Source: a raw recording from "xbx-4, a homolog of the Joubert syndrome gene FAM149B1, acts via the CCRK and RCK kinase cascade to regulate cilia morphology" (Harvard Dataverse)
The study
The authors examine XBX-4, the worm homolog of the Joubert syndrome protein FAM149B1, in sensory cilia of live wild-type and dyf-18 mutant worms. DYF-18 is the worm's CCRK kinase.

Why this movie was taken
It is one of many time-lapses made to follow GFP-tagged XBX-4 in AWA, amphid and phasmid cilia, for kymographs and particle velocities. All recordings were deposited, including those filed as not moving or discarded, so particle movement should not be assumed here. Filmed is the head of a dyf-18(ok200) mutant, at the cilia of the AWA olfactory neuron. Grey is XBX-4::GFP, from a gpa-4-derived AWA promoter (promoter and tag order inferred from the file name); dendrites and tissue autofluorescence may also appear. Single plane, one channel, 0.133 µm per pixel (full field about 68 µm), 239 frames 0.302 s apart, 0 to 71.9 s. Each frame averages 3 raw frames. Contrast is fixed, with light smoothing and gamma 0.58; bright spots may clip, and bleaching is not corrected. The stack was probably motion-aligned: shifting black edges and whole-image jumps or rotations can be artefacts. No stimulus is recorded; age, immobilisation and body orientation are unknown.

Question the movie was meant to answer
How is XBX-4::GFP distributed in the AWA cilia of a dyf-18 mutant, and does any of the signal change position over time?

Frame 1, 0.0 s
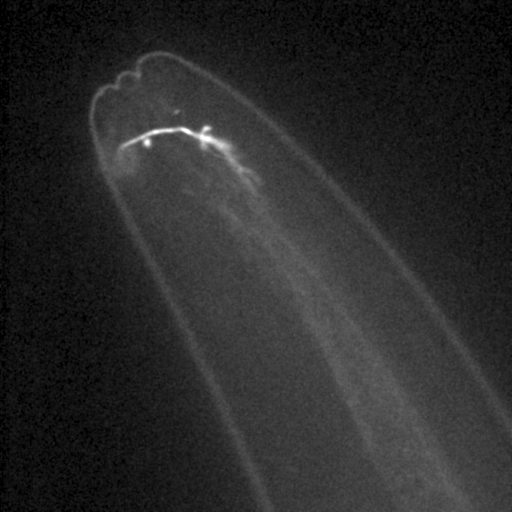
The AWA olfactory neurons each send a dendrite to the nose, where it ends in a cilium embedded in the amphid sheath glia. The wild-type cilium branches into a fan of fine filaments, giving a large membrane for odorant receptors such as the diacetyl receptor ODR-10. Intraflagellar transport (IFT), driven by kinesin-2 outward and dynein inward, builds and maintains such cilia. DYF-18/CCRK acts with the MAK kinase DYF-5 to restrain cilium length and tune axonemal microtubules; in other work, losing either leaves AWA cilia longer and less branched. The experiment asks where XBX-4 goes without DYF-18, and whether it travels.

At the start, XBX-4::GFP is strongly concentrated in the AWA ending just behind the lips, rather than spread along a dendrite. It fills a long, mostly unbranched process about 12 µm long, a shape consistent with the mutant phenotype, although no wild-type cilium is shown. This process meets a knot of short stubs, and dimmer frayed strands, one of them forked, continue rearward for several micrometres. The knot may be a branching region or lie near the ciliary base, but no base marker settles this. If it is the base, the strands could be distal dendrite with branches of the periciliary membrane, which AWA is known to form when IFT fails (PMC11593760). A separate bright spot beside the process could be a swelling or a piece of cilium seen end-on. The faint posterior band is probably pharynx and other tissue. One frame cannot show transport.

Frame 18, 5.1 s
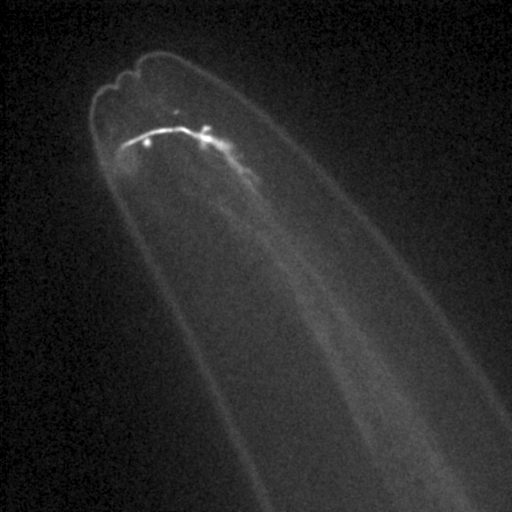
The AWA ending moves XBX-4::GFP outward along its long process, from the knot toward the far end, in a series of bright patches on top of a continuous signal. One patch lies about 3.6 µm beyond the knot at 1.5 s and nearly 6 µm beyond it at 5.1 s, roughly 0.6 µm/s, and others run ahead of it toward the far end. Their steady, one-way progress is what motor-driven cargo does; diffusion would spread and fade a patch. In other work, kinesin-II moves at about 0.5 µm/s in worm sensory cilia (PMC7018031), so XBX-4 is probably riding with IFT, although no IFT protein is labelled here. The direction also makes the knot the likelier ciliary base, since IFT trains set out from the base toward the tip.

The patches stand only modestly above the surrounding signal, so the process looks evenly filled when single moments are compared. Much of the XBX-4 may be unresolved trains or a diffusing or held pool.

The ending itself keeps its shape. The separate spot and the stubs hold their places, which fits fixed swellings or cilium pieces rather than cargo. Small changes in the tissue behind are probably slight head movement.

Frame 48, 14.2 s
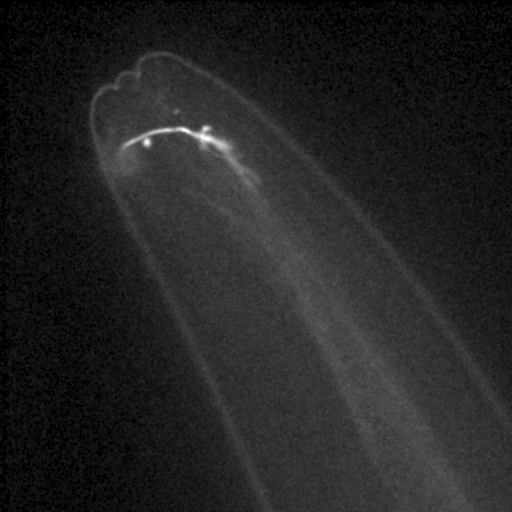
The AWA ending keeps carrying XBX-4::GFP outward. The patch already under way completes its run, coming within about half a micrometre of the visible far end near 12.4 s at an average of about 0.7 µm/s, and two or three weaker ones follow it along the outer half of the process. Fresh XBX-4 then enters from the other end: a new patch is about 2 µm beyond the knot at 12 s, and a brighter one appears just beyond the knot near 13.5 s. The knot thus acts as a source, as expected if it holds the ciliary base where trains are loaded and released.

No matching patches are seen coming back. In other cilia, dynein returns IFT components to the base, so any returning XBX-4 is probably dimmer, more scattered or diffusing.

The process stays filled overall because arriving patches add only a fraction to the signal already there. The spot, the stubs and the forked strand behind the knot keep their places. The whole head, cuticle included, fades a little, so bleaching rather than loss of XBX-4 explains the gradual dimming. The hazy glow at the far end persists; if it is out-of-focus cilium, 12 µm is a minimum length.

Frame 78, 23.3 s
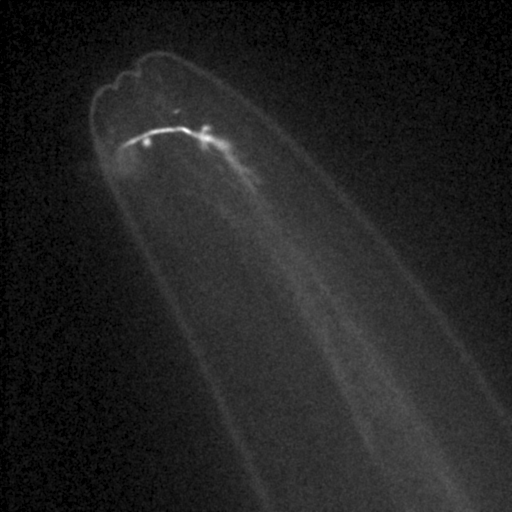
The AWA ending sends two strong XBX-4::GFP patches down the process about 3.6 s apart. The leader passes the middle of the process at about 17 to 18 s and nears the far end by 23 s; the brighter follower passes the same stretch at about 21 s, and a third sets out from the knot near 21.5 s. They run at roughly 0.65 to 0.75 µm/s once well clear of the knot and somewhat slower just beyond it. In other worm cilia, kinesin-driven trains also speed up over the first micrometre as they clear the transition zone (PMC11043347), so the slow start weakly supports a ciliary base at the knot. The uneven spacing suggests that release from the base, rather than speed along the axoneme, sets how much XBX-4 is under way at a time.

The spot beside the process, the stubs and the fainter speck nearer the lips do not move, so they are unlikely to be this travelling cargo; ciliary or membrane swellings, or filaments crossing the focal plane, fit better.

The knot, spot and strands keep dimming together with the rest of the head, which bleaching, perhaps with slight defocus, explains. The passing patches briefly offset this in the middle of the process.

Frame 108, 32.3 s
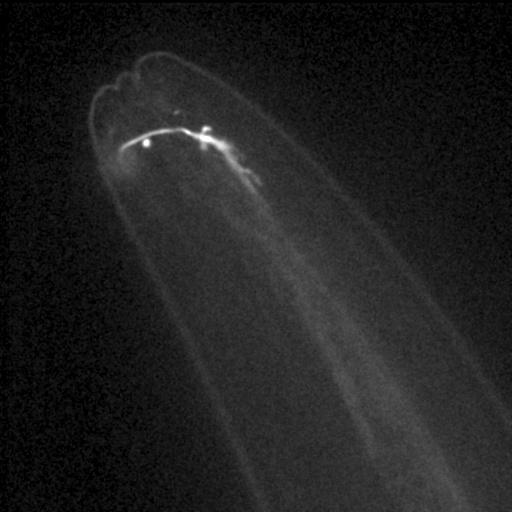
The AWA ending continues to carry XBX-4::GFP outward through an abrupt change of focus. The earlier pair finishes its run: the leader is at the far end by about 26 s and the follower is well into the outer third. The third patch passes mid-process near 28 s, and by 31 to 32 s another, dimmer one is leaving the knot. Traffic on both sides of the focus change keeps the same direction and similar speed, so the motors were not visibly disturbed.

Between about 29 and 30 s the spot, the stubs, the knot and the strands all brighten by up to half, while the middle of the process dims by about a third. The cuticle and the pharyngeal band hardly change. Structures that brighten and dim together within one second, with none moving along the cilium, show a small tilt or depth shift of the head relative to the focal plane. XBX-4 arriving by transport would have spread along the process over many seconds.

The strands now separate into fine filaments, and the forked one seen from the start becomes crisp. It is a lasting branch that carries XBX-4, either ciliary or of the periciliary membrane. At the far end the process bends into the hazy glow, supporting a cilium that continues out of focus.

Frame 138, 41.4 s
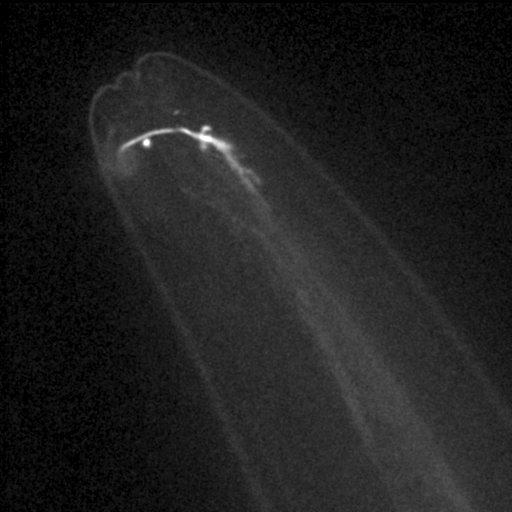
The AWA ending again moves XBX-4::GFP outward, though weakly at first. A faint patch creeps along the proximal half of the process until about 40 s at roughly 0.6 µm/s, while an earlier one reaches the outer part near 38 s. A stronger patch then leaves the knot at about 38.5 s and is some 3 µm out by 41 s. The long gap between strong departures suggests that XBX-4 is loaded or released irregularly at the base rather than streaming at a fixed rate.

The spot beside the process, the stubs and the fainter speck nearer the lips hold their positions, as does the forked filament behind the knot. No steady movement can be made out in the strands themselves. If they are dendrite or periciliary membrane, the visible traffic begins where the cilium does.

Faint streaks in the deeper tissue, probably the front of the pharynx or its lining, appear, fade and reappear while the cilium stays sharp. Local pharyngeal or head-muscle movement could do this without disturbing a cilium held in its glial sheath. The far end looks slightly more hooked near 41 s, a few seconds after a patch passed toward it, so arriving XBX-4 may be lighting up a bend that is already there; growth is not needed to explain it.

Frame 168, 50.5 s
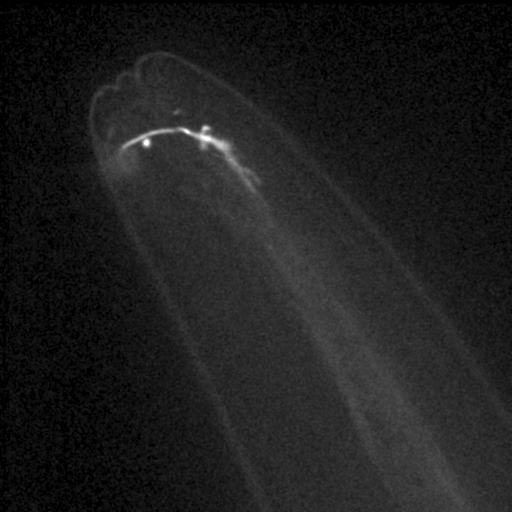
The AWA ending carries one strong XBX-4::GFP patch most of the way along the process in this interval, showing transport clearly. It passes mid-process at about 45 s and lies about 9.4 µm beyond the knot at 50 s, averaging about 0.7 µm/s. A still brighter patch emerges beyond the knot at about 48 s, visible by eye as a bright length of the process that slides outward. Each patch holds together over micrometres, as expected of XBX-4 bound to a moving train; freely diffusing protein would smear out in that time.

The patches meet no lasting pile-up inside the visible process, so cargo does not jam on the way. The far end leaves focus, which hides whether XBX-4 collects at the true tip.

The stubs, the neighbouring spot, the faint speck and the forked filament behind the knot all keep their places, so the ending's structure is stable while its contents move. Deeper in the head, a faint streak reappears near 46 s and fades again while the cilium stays sharp, which again fits local pharyngeal or muscle movement around a steadily held ending.

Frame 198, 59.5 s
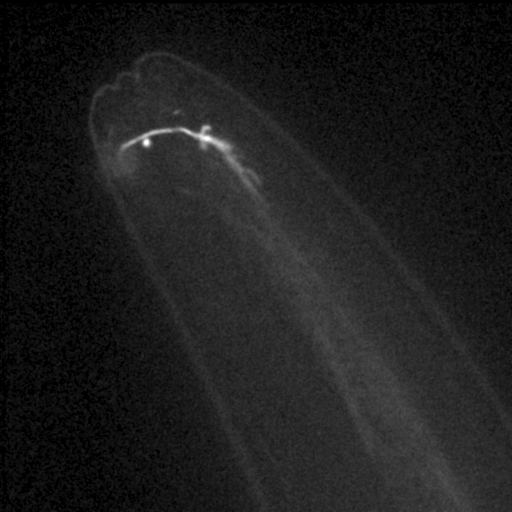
The AWA ending transports its brightest XBX-4::GFP patch of the recording so far along the process. The patch, up to about a quarter brighter than its surroundings, passes mid-process at about 55 s and lies some 8 µm beyond the knot at 59.5 s, a steady 0.65 µm/s. The patch ahead of it reaches the visible end near 53 s, and smaller ones follow from the knot at about 56 s. A patch this bright that stays compact for 8 µm probably holds many XBX-4 molecules on one train or on trains released together.

No returning patch of similar strength appears. Outward delivery without visible build-up along the process implies that XBX-4 leaves the trains and comes back in a dimmer form, by diffusion or in smaller retrograde trains, or collects beyond the focal plane.

The spot, the stubs, the speck and the curved filament behind the knot stay put. The whole head continues to fade gently, consistent with bleaching. The far end shows its hook again between about 54 and 57 s, just after the earlier patch arrived, as expected if incoming XBX-4 adds signal to a fixed bend. Faint deeper streaks shift while the cilium stays sharp, consistent with slight pharyngeal or muscle movement.

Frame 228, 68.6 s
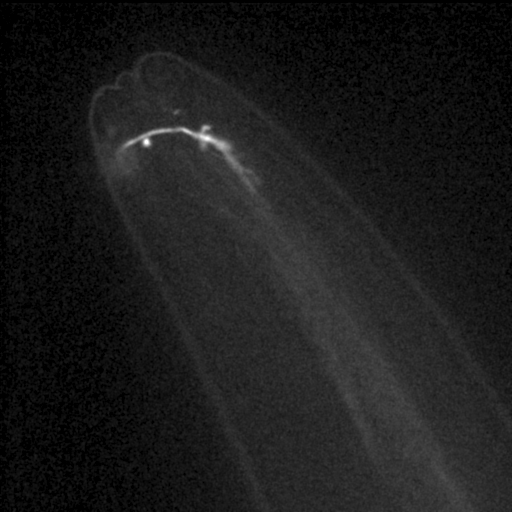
The AWA ending completes one full delivery: the bright XBX-4::GFP patch that left the knot near 48 s nears the visible far end at about 64 s, having covered some 10.5 µm at about 0.7 µm/s. Weaker patches follow at closer spacing, one at about 0.55 µm/s, and a new strong one leaves the knot at about 64.5 s. XBX-4 can therefore travel outward over the whole visible length of this process without DYF-18, so the kinase is not required for that movement. Whether the mutation changes its speed or frequency cannot be told without matched wild-type recordings. Loss of DYF-5, which acts downstream of DYF-18, is reported to slow the kinesin-2 motors (cited in PMC12158429), so such a comparison is worth making.

The transgene could exceed native levels, and no marker confirms the ciliary boundary, so loading at the base may differ for the normal protein.

The far end's hook is clear at about 64 to 67 s and then softens. This follows the patch's arrival by a few seconds, so part of the change is probably cargo entering the bend, with focus contributing. The stubs, spot and speck keep their places. Slight changes in the strands and deeper streaks fit small head or pharyngeal movement better than filament loss.

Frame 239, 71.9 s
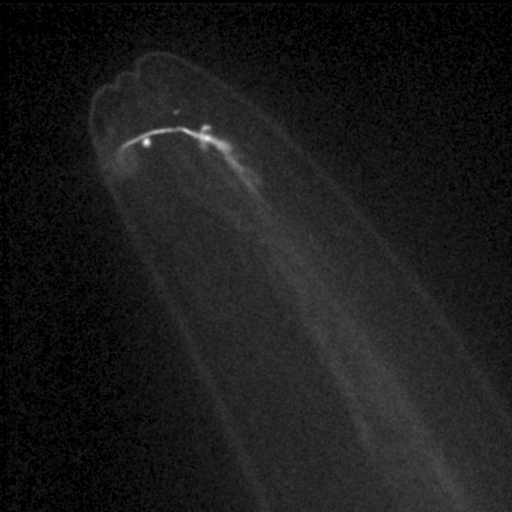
The AWA ending is still carrying XBX-4::GFP outward when the recording stops. The patch that left the knot at about 64.5 s reaches roughly 5 µm beyond it by 71.4 s, at about 0.6 µm/s, and smaller ones pass along the outer half. Transport in one direction has thus continued for the full 72 s, with a detectable patch passing mid-process about every five seconds, while the ending around it has not changed shape.

The simplest reading is that XBX-4 travels with anterograde IFT from a base at or near the knot, on top of a larger signal that is held, diffusing or too finely spaced to resolve. Retrograde return is not seen, and dim or scattered return traffic would escape notice.

The stubs, the neighbouring spot and the faint speck have not moved relative to the process. Their stillness beside moving cargo shows that they are fixed structures and not stalled parts of the same stream that later move on. Faint curved streaks deeper in the head probably reflect slight pharyngeal or muscle movement.

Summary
AWA cilia provide receptor membrane for smell, and intraflagellar transport (IFT) builds and maintains them. In other work, the kinases DYF-18 and DYF-5 restrain cilium length and tune axonemal microtubules. In this *dyf-18* mutant, XBX-4::GFP marks one AWA ending: a long, mostly unbranched process of about 12 µm, a knot of stubs, and dimmer strands behind it, one of them forked.

From 0 to 71.9 s, patches of XBX-4 travel along the process from the knot to the far end at about 0.55 to 0.75 µm/s. One passes mid-process about every five seconds, and the clearest leaves the knot near 48 s and nears the far end at about 64 s. The patches add roughly 5 to 25% to a continuous signal. No comparable return movement is seen. The shape of the ending does not change, and the stubs, the neighbouring spot and a faint speck nearer the lips keep their places.

Between 29 and 30 s the knot, spot and strands brighten while the middle of the process dims, which fits a small tilt or depth shift. The whole head fades steadily, probably by bleaching. Deeper streaks probably reflect slight pharyngeal or muscle movement.

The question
The movie answers both parts for this animal. For distribution, XBX-4::GFP is concentrated along the long process and knot, with weaker signal in the strands behind. This is probably ciliary, but the base and transition zone are unmarked, and the far end leaves focus. For movement, some of the signal clearly changes position: it moves one way, outward, as a kymograph of all 239 frames shows and as the brightest patch shows by eye from about 49 to 57 s. Speed and direction fit anterograde IFT, but no IFT protein is labelled. Return traffic below about a tenth of the local signal could be missed, and slow exchange within the continuous signal cannot be judged. XBX-4 can therefore travel without DYF-18. Another *dyf-18* recording from the collection also carries strongly one-way traffic along one AWA filament. Without matched wild-type speeds, neither shows what losing DYF-18 changed.

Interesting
XBX-4 leaves the knot irregularly, with strong patches separated by gaps of several seconds. Loading onto trains at the base may be the limiting step, or trains may leave at a steady rate with variable XBX-4 cargo. Confidence in the irregularity is good; its cause is a guess. Filming XBX-4 with an IFT-B marker in another colour, in mutant and wild type, would separate these.

Outward traffic is obvious and return traffic is not. XBX-4 may come off at the tip and diffuse back, or return in smaller trains; a pile-up beyond the focal plane is also possible. Bleaching the outer process and following recovery, with a z-stack of the tip, would test this. The far end's hook brightens a few seconds after patches pass toward it, which suggests that the cilium continues through the bend.

The knot is where visible traffic begins, so it is probably the ciliary base. The stubs and forked strand could then be branches of the periciliary membrane, which AWA forms when IFT is blocked (PMC11593760), or stunted ciliary branches. The spot beside the process is stationary and could be a swelling, a vesicle in the sheath glia, or a filament seen end-on. Base and transition-zone markers, with a z-stack and a glial label, would tell.

